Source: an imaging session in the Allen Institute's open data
# Inhibitory cells in visual cortex hold on to a motionless pattern, and signal it more strongly when the mouse moves

A picture that stays still might be expected to fade from visual cortex as the neurons adapt. In this mouse, early in training, it did not fade from the inhibitory cells. Twenty seconds after a striped pattern appeared, they still signalled which one was on the screen, even between two patterns of the same orientation. When the mouse licked or shifted its body, that signal usually grew stronger, although nothing on the screen had changed.

Replacing the picture had an unexpected effect too. It excited the inhibitory population for about half a second, then left it less active than before for several seconds. The cells lowered most by a new picture tended to be those kept active longest by movement.

## The circuit and the experiment

Inhibitory neurons in primary visual cortex (V1) come in several families. Parvalbumin (PV) cells deliver fast inhibition near the cell bodies of excitatory neurons. Somatostatin (SST) cells inhibit dendrites. VIP cells mainly inhibit other inhibitory cells, especially SST cells, which inhibit them in return. Neurogliaform cells, common near the surface, spread a slower inhibition. Here all families carried the same calcium indicator, jGCaMP8s, so every family name attached to a result below is a guess.

The recording followed 656 inhibitory cells for an hour in one six-month-old male mouse. They lay in eight planes, 36 to 303 µm deep, under a patch of V1 400 µm wide. Each plane was imaged 10.7 times a second. Activity is given as percentage change in fluorescence (ΔF/F).

The mouse was in the first stage of a change-detection task. In this protocol a static grating fills the screen until another replaces it, with no blank between them. A lick within about a second of the change earns water, and a premature lick postpones the change. There were 307 changes, each by a right angle, and a grating stayed for a median of 9.2 s and at most 43 s.

The four gratings were rotated by 0°, 90°, 180° and 270°. The 0° and 180° gratings share an orientation, as do 90° and 270°, and I call each pair twins. Twins presumably differ in where their light and dark bars fall, though the images were not available to confirm this.

The mouse had barely learned the task. It earned water on 58 of 293 changes (20%), against 12% expected from its licking at comparable moments without a change. Another 14 changes brought free water. It almost never ran, moving forward faster than 2 cm/s for 0.4% of the session. Instead it sat, fidgeted and tried the spout, which allows vision and small movements to be seen apart.

## 1. The standing grating stays in the inhibitory population

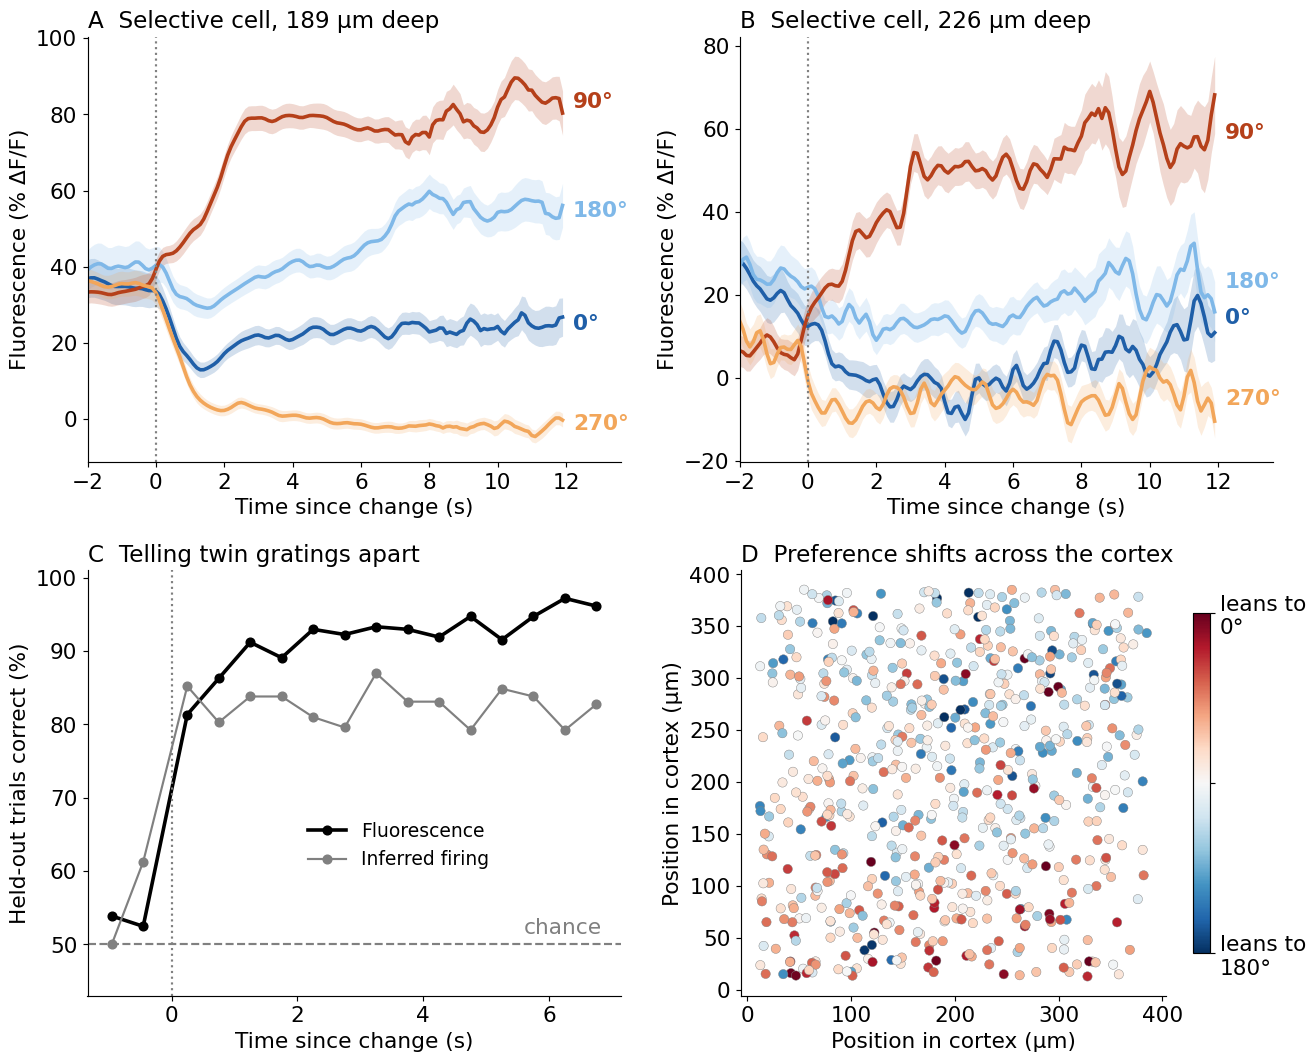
*A, B: two of the most selective cells, averaged for each grating. C: how well the population separates twins in half-second windows. Firing inferred from fluorescence is blurred in time and rises slightly early. D: each cell's leaning between one pair of twins, relative to the population, with all depths overlaid. Shading in all figures shows standard errors.*

Four to seven seconds after a change, 72% of cells were active at a level that depended on the grating, over and above fluctuations shared by the whole population. With the grating labels shifted to the wrong trials, fewer than 1% were. Most preferences were modest: the median selective cell differed by 5% ΔF/F between its best and worst grating. A few were very large. The cell in panel A held near 80% for one grating and near zero for its twin.

Orientation had no special standing. Twins evoked population patterns as different as those evoked by perpendicular gratings, 0.16 against 0.17 standard deviations per cell. Overall, 57% of cells separated at least one pair of twins.

On held-out trials, the population identified the correct twin 81% of the time in the first half second and 96% of the time at seven seconds. Before the change it was at chance. It was right in the twentieth second of all 29 gratings that lasted so long. The mouse licked during 27 of these, but movement was not required, since accuracy at 4–7 s was 98% in 83 trials with no licks and a nearly still wheel.

In fluorescence the difference between twins nearly doubled over seven seconds. That growth is less certain than the persistence. In inferred firing, the difference was largest at onset and accuracy stayed flat at 79–87%, so slowly accumulating calcium may supply some of the rise.

The likely source of the pattern is sustained input from neurons that see a light or dark bar, or an edge, at one place in the visual field. Tiny eye movements could keep that input alive. Whatever inhibitory cells pool from their neighbours, the pooling here did not erase the difference between twins.

Once a grating was replaced, its pattern halved in about 0.6 s and was gone by 3 s. Yet it left an aftereffect, a different and weaker pattern. At 4–7 s the population still revealed which twin had come before on 83% of trials. Adaptation to the old bars may alter the response to the new ones.

## 2. One pair of twins leaves a coarse map

If twins differ in bar position, preference should vary across V1, because V1 is a map of the visual field. For the 0° and 180° pair it did. In the third of the field at one edge, 77% of cells leaned towards 0° relative to the population. In the opposite third, 39% did.

The correlation between preference and position was 0.34, beyond all of 1,000 shuffles. It had the same sign in all eight planes and in both halves of the session. The gradient was clearer in the neuropil, the mesh of inhibitory fibres around the cells (0.64), and it remained in the cell bodies when that surrounding signal was fully subtracted (0.24).

My guess is that this is the footprint of a bar on the cortex. Two things limit that reading. Neighbouring cells often had opposite preferences, so position explains only about a tenth of the variation. And the 90° and 270° pair gave no gradient common to all depths (0.04). The upper four planes did show one (0.31), but along roughly the same axis, whereas perpendicular bars should give a perpendicular one.

## 3. A change brings a brief burst and a long dip

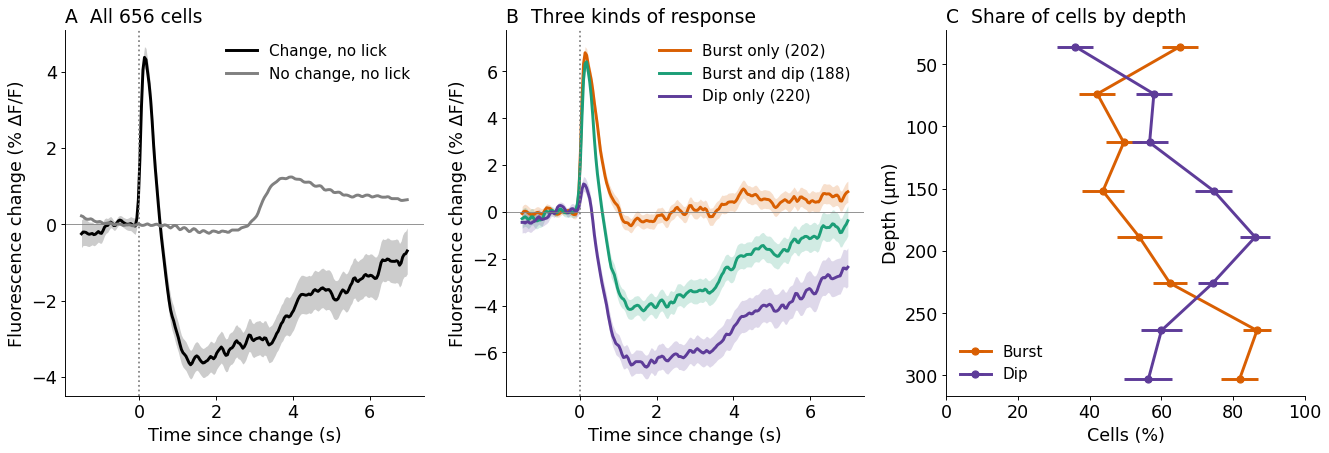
*Responses to 180 changes followed by at least 3 s without licking. The grey control is lick-free for the same period and steps up when licking can resume. The groups in B are defined by these responses.*

When the mouse let a change pass, 59% of cells gave a burst. The population peaked at 4.4% ΔF/F about 0.15 s after the change. The strongly bursting cells rose almost together, mostly within one imaging frame of each other.

By 0.6 s the population had fallen below its starting level. From one to three seconds it lay 3.2% lower than at equally lick-free moments without a change. In this period 62% of cells were suppressed and only 4% were raised. Recovery was still incomplete at six seconds. The dip followed all four gratings, was similar in both halves of the session, and remained at 2.8% when the wheel was nearly still.

Cells mixed the two responses in different proportions: 202 showed only the burst, 220 only the dip and 188 both. These are divisions of a continuum, but a cell's place on it was reliable. Burst size and dip size each correlated at about 0.8 between alternate trials.

The mixture changed with depth. Bursts occurred in 85% of cells at 264–303 µm, 46% at 74–113 µm and 65% in the topmost plane. Dips were commonest at 152–226 µm, where 78% of cells showed one, against 36% in the topmost plane. Full subtraction of the neuropil, a harsh test because those fibres share the cells' activity, reduced the overall shares to 29% bursting and 44% dipping. Bursts were still commonest at the bottom and dips in the middle.

A fast burst concentrated in deeper cells fits feedforward excitation of PV cells. The dip resembles what is known of VIP cells, many of which are suppressed by high-contrast gratings (Millman et al., 2020, eLife) and by familiar images in later stages of this task (Garrett et al., 2020, eLife). Here the screen always held a grating, so the dip followed the replacement of one pattern by another. One possibility is that a fresh grating recruits a suppressive input that then adapts. The dip involves too many cells to be VIP cells alone, so a general fall in local excitation probably contributes. No excitatory cells were recorded to check this.

## 4. Nearly every cell rises before a lick, along with the body

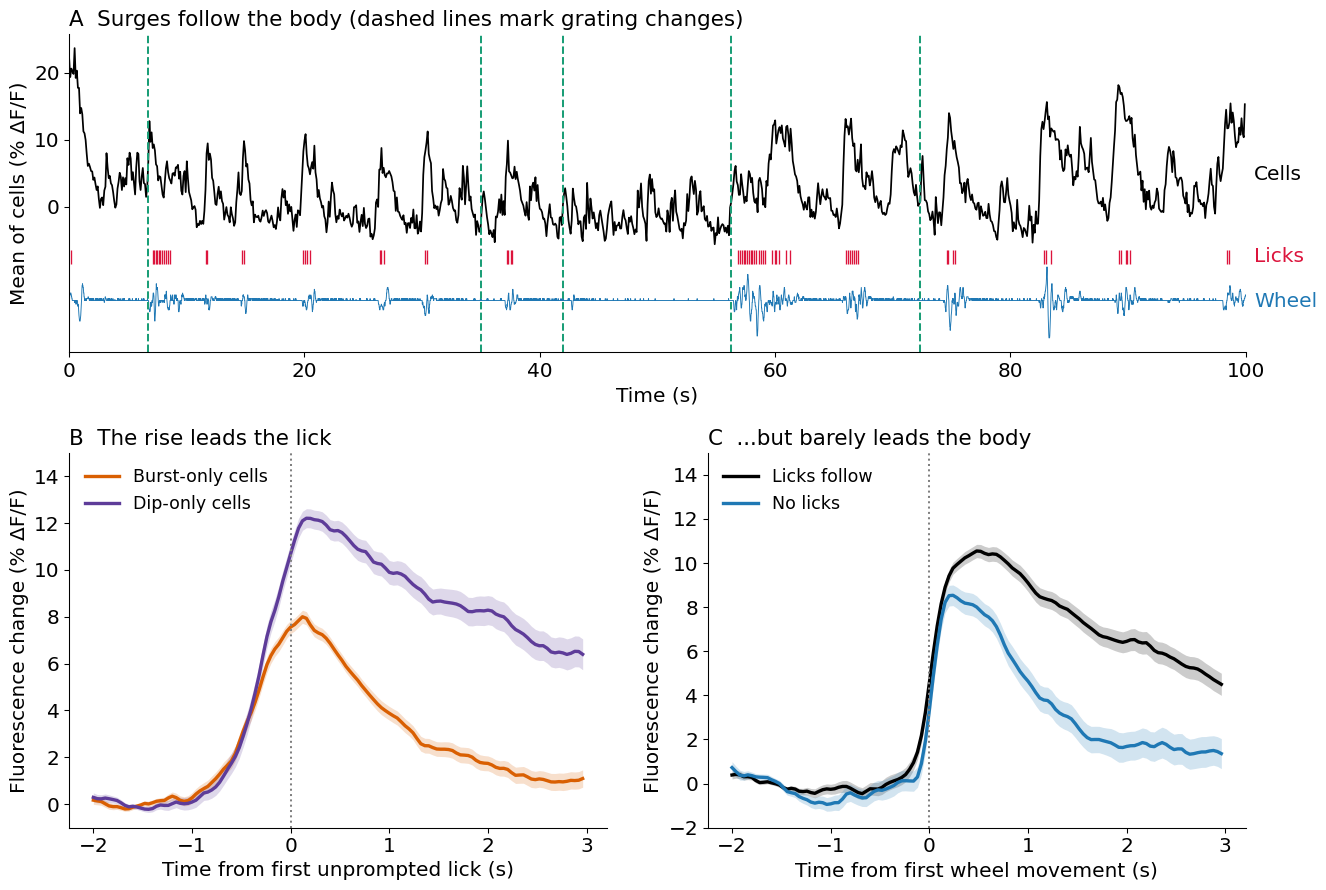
*A: 100 s of population activity. B: activity around licks made without a change. C: activity around the first movement of the wheel.*

On average, the mouse's own actions moved these cells more than the changes did. It made 192 unprompted bouts of licking, each at least three seconds after any change or earlier lick. In the last 0.4 s before the tongue touched the spout, 97% of cells were already above baseline and only four cells were below it. The share was 74% after full neuropil subtraction. Just after contact the population stood 10% above baseline, more than twice the peak of the visual burst.

The average rise began about three quarters of a second before the lick, which could pass for a plan to lick. The wheel argues against that. The body moved a median of 0.37 s before the tongue arrived. Measured from that movement, the cells began rising only 0.1 to 0.2 s early and reached half their peak just after it. Also, 87 fidgets with no lick at all recruited 96% of cells, with a similar ranking of strong and weak responders (correlation 0.79).

The cells joined in a loose but repeatable order. Among 424 strongly driven cells, the middle 80% reached half their peak between 0.44 and 0.18 s before the lick, and the order correlated at 0.51 between alternate bouts. Cells with a visual burst led dip-only cells by about 60 ms, a gap small enough to reflect differences in calcium handling.

Running is known to raise activity in PV, SST and VIP cells during visual stimulation (Pakan et al., 2016, eLife). Here a twitch of a seated mouse was enough. A shared arousal or motor signal is the probable cause. Its early start suggests that it is not solely feedback from the movement, though the wheel would miss earlier movements of the face.

## 5. New pictures and movement pull the same cells in opposite directions

The two ends of the visual continuum treated movement differently. Burst-only cells responded briefly, keeping 22% of their peak two seconds after an unprompted lick. Dip-only cells kept 68%. Across all cells, a deeper dip after a change went with more lingering activity after a lick (rank correlation 0.53 in magnitude, or 0.41 allowing for how noisy each cell was). The link was much weaker in inferred firing, so slow calcium clearance may contribute. It is unlikely to be the whole explanation, because dip-only cells fell halfway into their dip within about 0.6 s.

The population thus seems to span two roles. Some cells mark events briefly, whether the event is on the screen or in the body. Others carry a slow level of activity that movement raises and a new picture lowers. Work that identified V1 inhibitory cells by their gene expression found that VIP cells and the rarer Sncg family are favoured by alert states, and that Sncg cells are suppressed by visual stimuli (Bugeon et al., 2022, Nature). Both are candidates for the slow group.

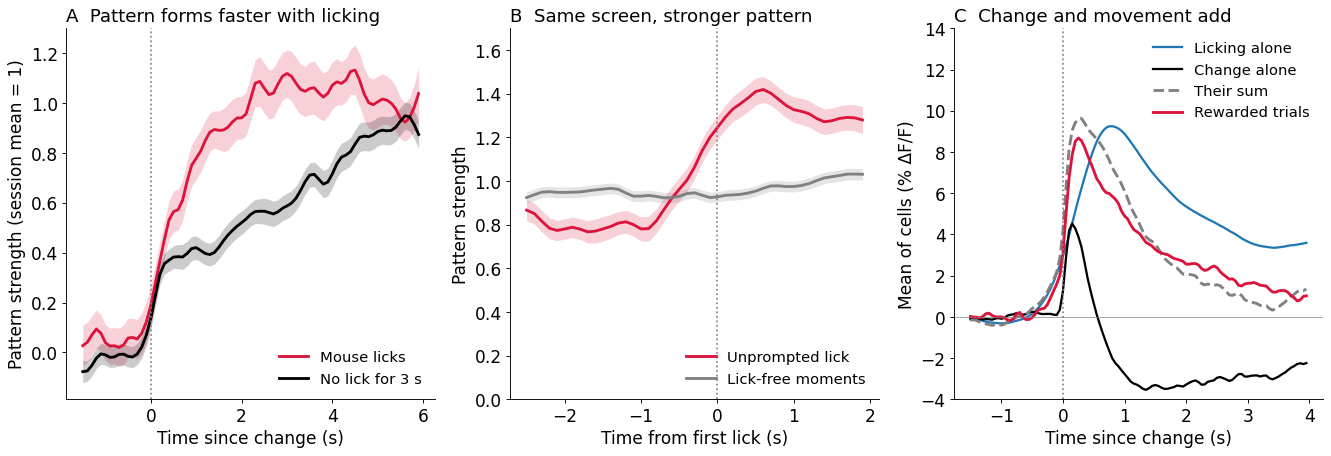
*A, B: strength of the pattern that separates the current grating from its twin, measured on held-out trials. Zero means no information and one is the session's usual level. C: the response on earned-reward trials compared with the sum of its parts.*

On rewarded trials the two influences met and roughly added (panel C). One to three seconds after a change, licking alone predicted a rise of 5.8% and the change alone a fall of 3.2%. Their sum, 2.6%, was close to the measured 2.8%. But fruitless bouts typically held two licks and rewarded bouts ten. The 17 fruitless bouts of five or more licks predict a sum near 6%, so the close match may be partly luck.

Dip-only cells rose by 9.0% after a fruitless bout but by just 2.5% after a rewarded one. That looks like suppression by reward, yet they rose as little when the mouse licked too late after a change and got nothing. About 12% of cells departed from the sum, in both directions, so a reward or drinking signal remains possible.

## 6. The picture's signature strengthens with movement

Movement did more than lift all cells together. The differences between cells that identify the grating also grew. Around unprompted licks, with the screen unchanged, the pattern separating twins rose from 0.79 to 1.34 times its usual strength. That is about 70% above the lull before the lick and 40% above lick-free moments, when it barely moved (0.95 to 0.97). The gain appeared for both pairs of twins, survived full neuropil subtraction and was also present in inferred firing. Fidgets without licks gave a similar increase, from 0.86 to 1.34.

A new pattern also formed faster with licking. One to three seconds after a change, its strength was about 0.96 when the mouse earned water and 0.50 when it did not lick. Neither success nor water was needed, since trials with late, unrewarded licks reached 0.84. A stronger sensory signal on correct trials could easily be taken for attention. Here it accompanied the action, correct or not.

Arousal may multiply the visual drive these cells receive, as locomotion is known to do for excitatory cells in V1. Alternatively, the movement may refresh the image on the retina. Head-fixed mice make rapid eye movements when they try to turn their heads (Zahler et al., 2021, eLife), and a small shift of gaze would renew the response to an adapted edge. An indicator that brightens disproportionately at high activity could also exaggerate the gain. Without eye and pupil measurements, these explanations cannot be separated.

## 7. Few cells are left out, and the burst persists as the mouse gives up

Only 43 cells (7%) had no detectable average response to a change. Of these, 36 still distinguished the standing gratings. That left seven cells with no detectable visual response, and six of them rose before licks. Cells that seemed to ignore the screen were therefore mostly responding on a slower timescale. After full neuropil subtraction the unresponsive share was nearer one in ten, and wholly silent cells may have escaped detection.

The cells also kept responding as the mouse gave up. Its success rate fell from 29% in the first quarter of the hour to 8% in the last, while the burst on missed changes was 4.6% in the first quarter and 4.3% in the last, with somewhat lower values between.

The burst was larger before successful licks than on misses. With the wheel still, its earliest part did not differ reliably (4.2% against 3.7%), but its peak did, at about 7% against 4.5%. The rise that precedes any lick could supply half or more of that gap. Population activity before the change did not reliably predict the outcome. The inhibitory circuit plainly registered changes that the mouse ignored. At this stage the limit on performance probably lies in motivation or in linking the change to a lick.

## How far this reaches

These results come from one patch of cortex in one mouse on one day, so they cannot show what learning changed. The focal planes drifted by less than 3 µm, and likely duplicates between planes were left out. So were cells at the image border, a few of which dimmed sharply with licking, probably through tissue motion. Smaller motion effects may remain.

Within those limits, the inhibitory cells carried three signals at once: a brief notice that the picture had changed, a slow level set by the opposing effects of change and movement, and a lasting pattern specific to the picture in view. Molecular identification of the same cells would show whether those signals belong to different families.

